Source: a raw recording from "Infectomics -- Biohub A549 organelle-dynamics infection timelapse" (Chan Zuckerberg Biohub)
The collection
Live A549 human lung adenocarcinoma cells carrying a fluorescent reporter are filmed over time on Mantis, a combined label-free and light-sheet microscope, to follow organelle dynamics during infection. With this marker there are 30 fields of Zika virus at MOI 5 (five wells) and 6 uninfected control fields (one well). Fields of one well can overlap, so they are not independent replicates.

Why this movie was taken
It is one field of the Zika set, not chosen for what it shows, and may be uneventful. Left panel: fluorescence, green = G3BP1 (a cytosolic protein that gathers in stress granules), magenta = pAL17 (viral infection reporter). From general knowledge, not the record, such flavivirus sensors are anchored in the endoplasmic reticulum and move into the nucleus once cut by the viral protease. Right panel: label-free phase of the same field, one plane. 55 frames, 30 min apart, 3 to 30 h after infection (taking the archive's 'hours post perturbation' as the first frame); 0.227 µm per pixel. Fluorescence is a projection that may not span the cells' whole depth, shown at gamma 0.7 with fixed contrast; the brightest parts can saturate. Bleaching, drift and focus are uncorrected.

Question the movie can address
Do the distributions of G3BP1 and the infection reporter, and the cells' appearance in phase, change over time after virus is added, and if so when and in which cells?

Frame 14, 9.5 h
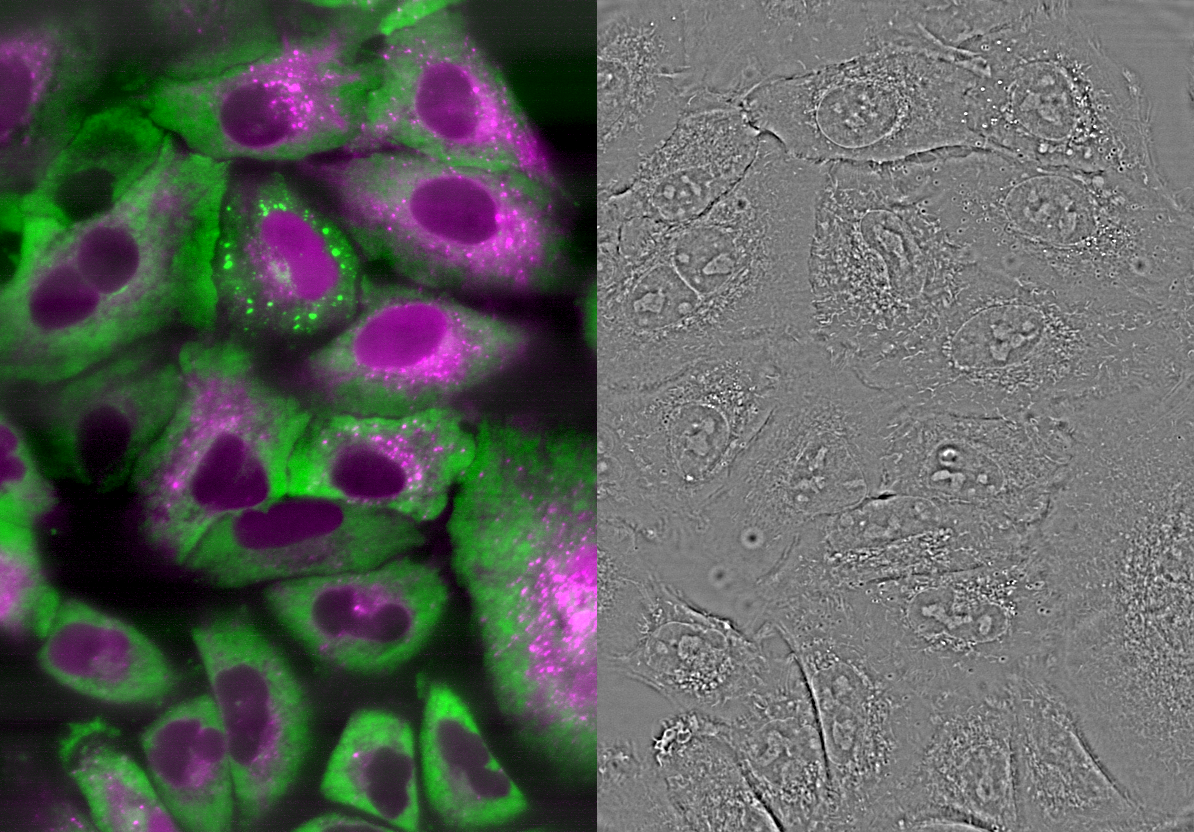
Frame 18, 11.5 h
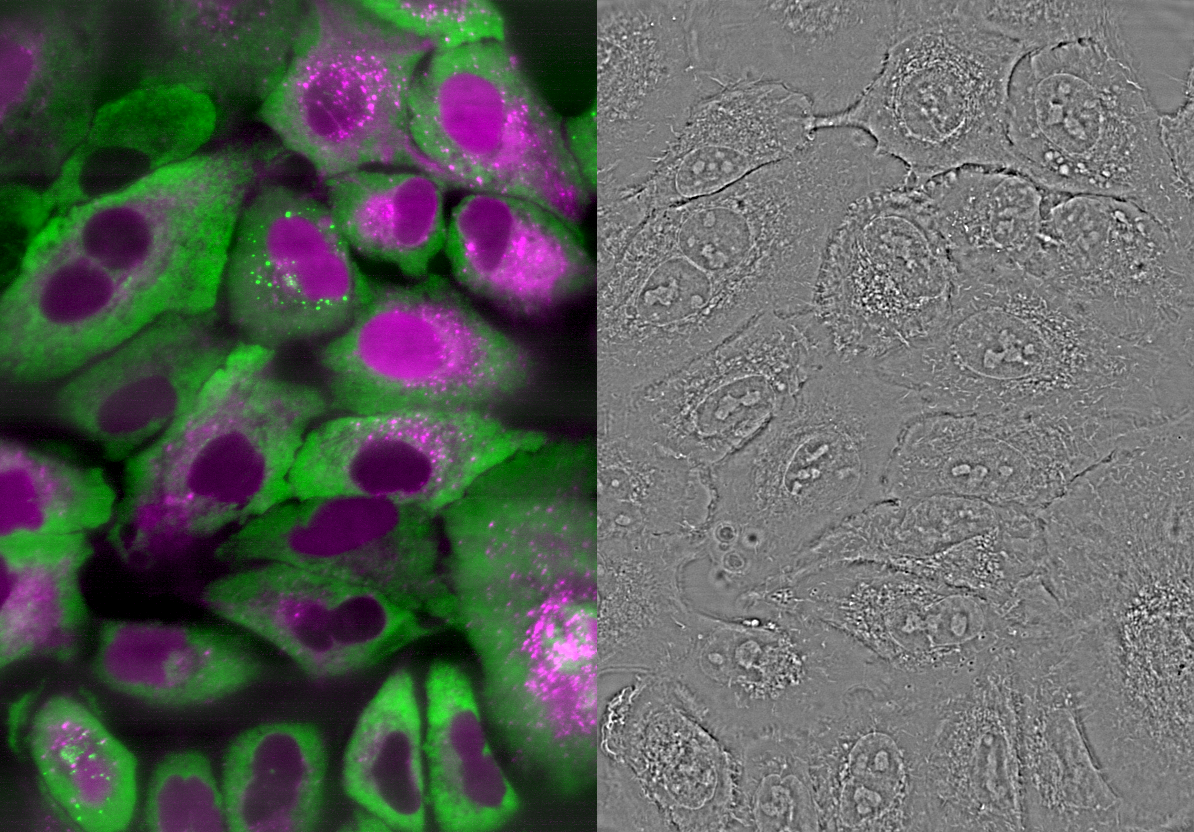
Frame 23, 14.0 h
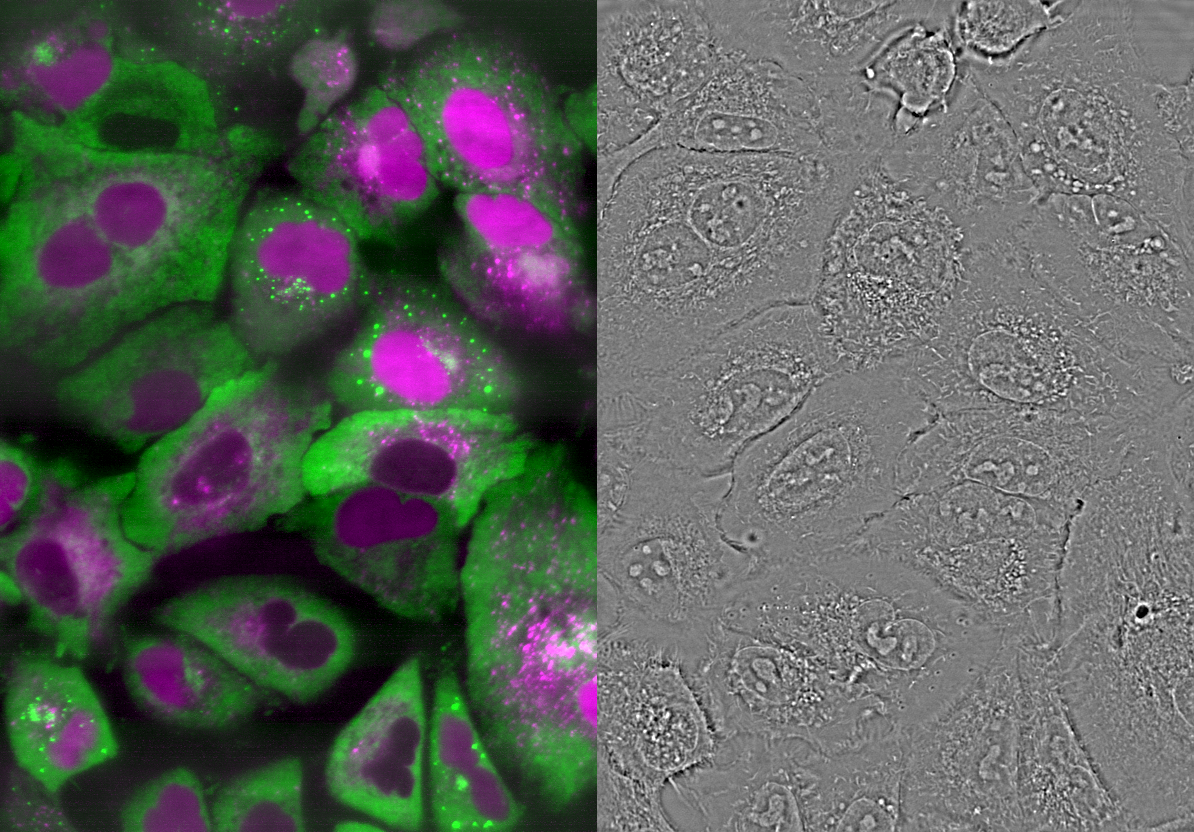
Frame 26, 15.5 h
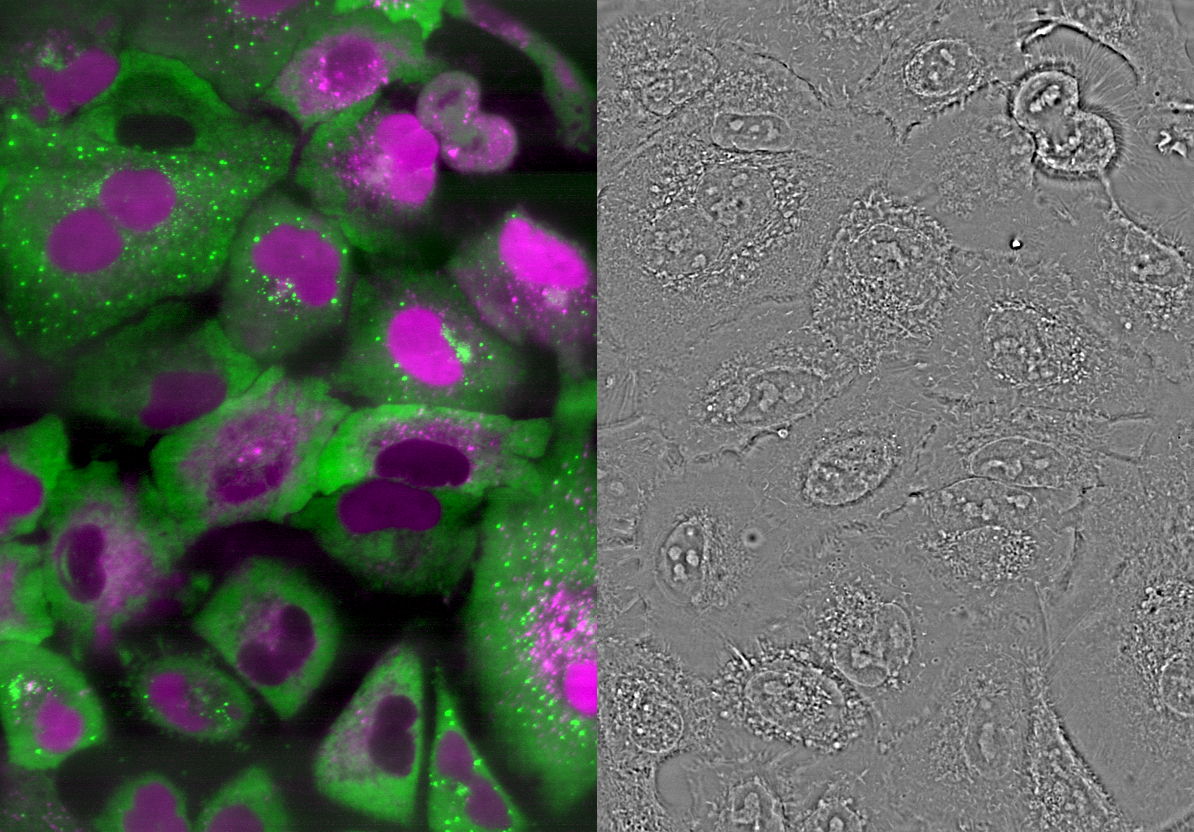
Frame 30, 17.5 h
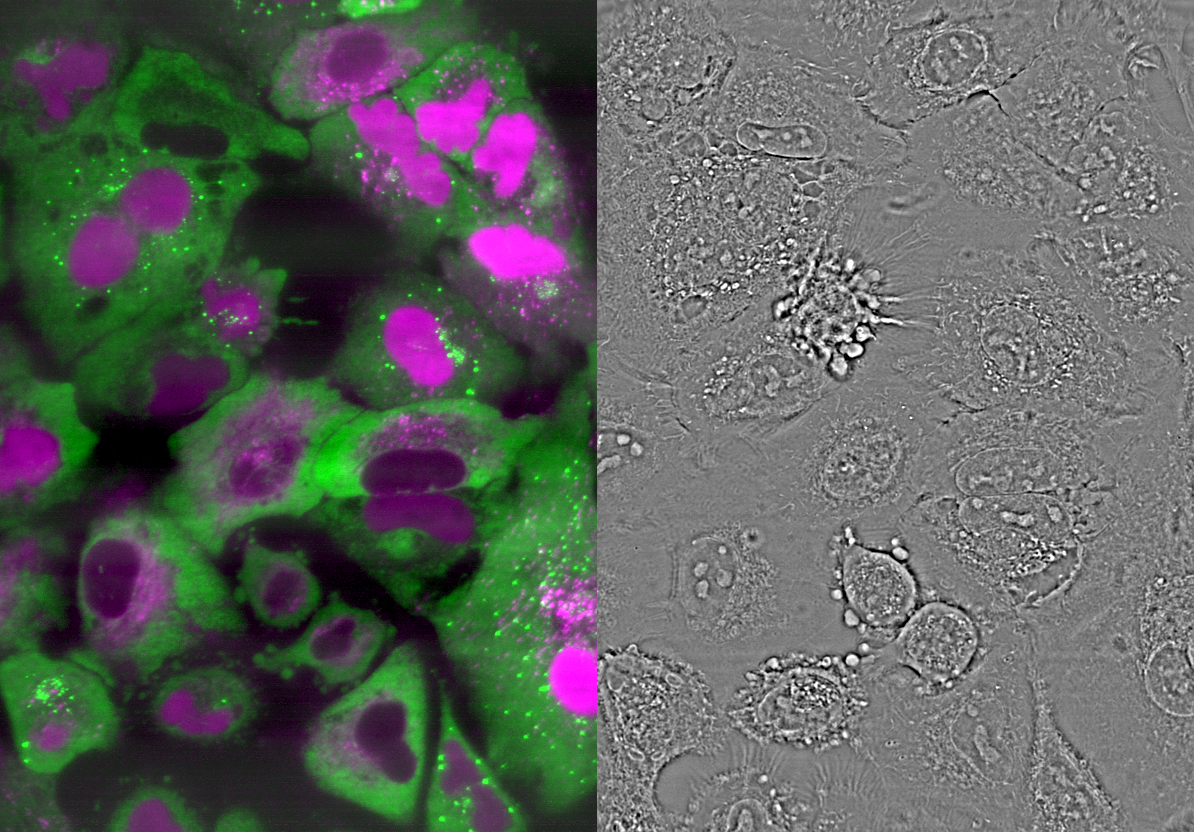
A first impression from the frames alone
G3BP1 assemblies change character within one living cell: coarse peripheral granules become small, sharp, perinuclear dots that last for hours. Frames: G3BP1 is diffuse at 8.5 h. At 9.0-9.5 h it is in coarse, unequal peripheral granules with a dim cytosol between them. From 10.5 h it is in smaller, rounder dots nearer the nucleus, with some diffuse G3BP1 back, and these persist to 17 h. Knowledge: A549 cells given double-stranded RNA form RNase L-dependent bodies that contain G3BP1 and differ from canonical stress granules (PMC7008361, from the notes). Inference: this may be a switch from PKR-type stress granules to RNase L-dependent bodies in one infected cell, rather than partial disassembly. Ordinary shrinkage or transport could look the same.

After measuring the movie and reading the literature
One infected cell's coarse G3BP1 granules turn fine
In one cell of a Zika-exposed culture, large G3BP1 clumps gave way within about an hour and a half to small dots near the nucleus that lasted until the cell died, but most other responding cells did not show this shrinkage, and what the dots are made of was not tested.

G3BP1 marks stress granules, made when translation stops, and smaller, rounder bodies that depend on the RNA-cutting enzyme RNase L. Whether a cell passed from one to the other cannot be tested here: there is no staining for composition and no RNase L or PKR knockout. Only shape, size and position are seen.

In 1 cell the change of form is real. It is diffuse at 8.5 h and full of coarse, uneven granules at 9.0-9.5 h; by 10.0-10.5 h these have given way to small dots, which remain until the cell detaches and blebs at 17.5 h. Median granule area falls from 0.72 to 0.26 µm², the share above 1 µm² from 30% to 6%, and dots lie closer to the nucleus, also relative to cell size. A looser detector shows a weaker, later fall. Neighbours are unchanged in the same frames, so focus or display is unlikely; projection could have merged some granules and exaggerated the coarse stage.

It is not the rule. Abrupt granules appear in all 4 other Zika movies opened and were not recognised in the 1 uninfected movie. Of 30 hand-picked onset cells, 22 kept granules, and in these size did not change (10 smaller, 7 larger, p=0.19). Among 12 cells with coarser onset granules, 4, focal included, were at least 40% smaller at 2.5 h and 3 were larger (criterion chosen afterwards). Eight of 30 lost most granules. A C5 cell with coarse granules at 3 h dissolved them all by 5.5 h.

The nearest paper opened, PMC7008361, shows that RNase L can trim drug-made stress granules to body-sized remnants, and that A549 cells given double-stranded RNA make the small bodies directly. PMC10830107 calls the two granules generally mutually exclusive. What is left as new is a single drug-free example of coarse-to-fine change in a Zika-exposed culture. I put conversion at about 20%, ripening of one granule class at 30%, ordinary partial disassembly at 30%, viral RNA or replication-membrane recruitment at 15%, artefact at 5%.

Some responders also have a juxtanuclear G3BP1 patch that becomes a bright dot cluster, in one cell seen before the scattered dots. Its frequency was not counted. G3BP1 is reported in Zika replication complexes (PMC6613768), so replication membranes are a plausible, untested site.

Verdict: observation confirmed in 1 cell; the switch in identity cannot be decided. Decisive test: the same movie in RNase L and PKR knockout reporter cells, imaged every few minutes, then stained.

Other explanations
A. Partial disassembly and inward movement of ordinary stress granules, no change of type: about 30%. For: number nearly steady, size falls, cytosol partly refills; a C5 cell with coarse granules at 3 h dissolves them by 5.5 h. Against: the focal residue lasts for hours.
B. Ripening or onset overshoot of one granule class: about 30% (part (a) above). For: main frames 22-23, many irregular specks to fewer bright dots in 30 min; some cells get coarser later. Against: the focal coarse granules last two frames and shrink rather than coarsen.
C. Viral RNA/G3BP1 condensates or recruitment to replication membranes: about 15%, more likely for the juxtanuclear patch. For: checks. Untested: no viral RNA marker.
D. Projection, focus, display, reporter overexpression or light stress: about 5%. Against: neighbours unchanged, none in one uninfected field. Controls come from a single well, and projection merging cannot be excluded as a contributor.

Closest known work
NEAREST: PMC7008361 (opened). RLBs are small, round G3BP1 dots distinct from stress granules. Live imaging shows pateamine A-induced stress granules reduced to RLB size by RNase L; A549 given poly(I:C) formed only RLBs, with no prior stress granules. It names RNase L-mediated conversion, and these granules in viral infection, as future work. Same: coarse G3BP1 granules leaving small ones. Differs: drug and dsRNA, with knockouts. LEFT AS NEW: one Zika-exposed A549 cell filmed through a coarse-to-fine change without drug, identity untested.
PMC10830107 (opened): stress granules and RLBs generally mutually exclusive, A549 makes only RLBs; G3BP1 condenses Zika RNA.
PMC9058542 (opened): disassembling stress granules leave RLBs.
PMC13426940 (opened): adenovirus mutants give stress granule-like or RLB-like granules in A549; fixed-cell time course, different mutants.
PMC9388085 (opened): live G3BP1 and PKR foci, dsRNA, A549.
PMC6613768 (opened): Zika limits stress granules; G3BP1 in replication complexes, Huh7.
PMC8177694 (opened): RNase L active in flavivirus infection; Zika replicates despite it.
PMC7307175 (abstract only): RNase L products promote PKR-mediated antiviral stress granules.
Whelan 2019, Zika and RNase L: cited in a check, not found by search, not opened.

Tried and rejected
Generality of shrinking: tested, not supported (22 persistent cells at +2.5 h: size p=0.19, number p=0.59, share above 1 µm² p=0.29, total granule intensity p=0.42). At +0.5 h the share above 1 µm² tended to rise (11 up, 8 down, p=0.08), the opposite direction. Inward movement across cells is only a trend (11 of 14 down, p=0.058 at +2.5 h; p=0.41 at +4 h). Unsaturated spots alone: 10 down, 5 up, p=0.04 at +2.5 h, p=0.51 at +4 h, uncorrected, not claimed. 8 of 30 cells lost most granules by +2.5 h; drift out of the tracking window could contribute. Automatic onset detection gave many false hits, including 15 in the control, so it is not used as incidence; the 30 cells were hand-picked from its montages, which is not blind. The focal reporter ratio before onset could not be measured.

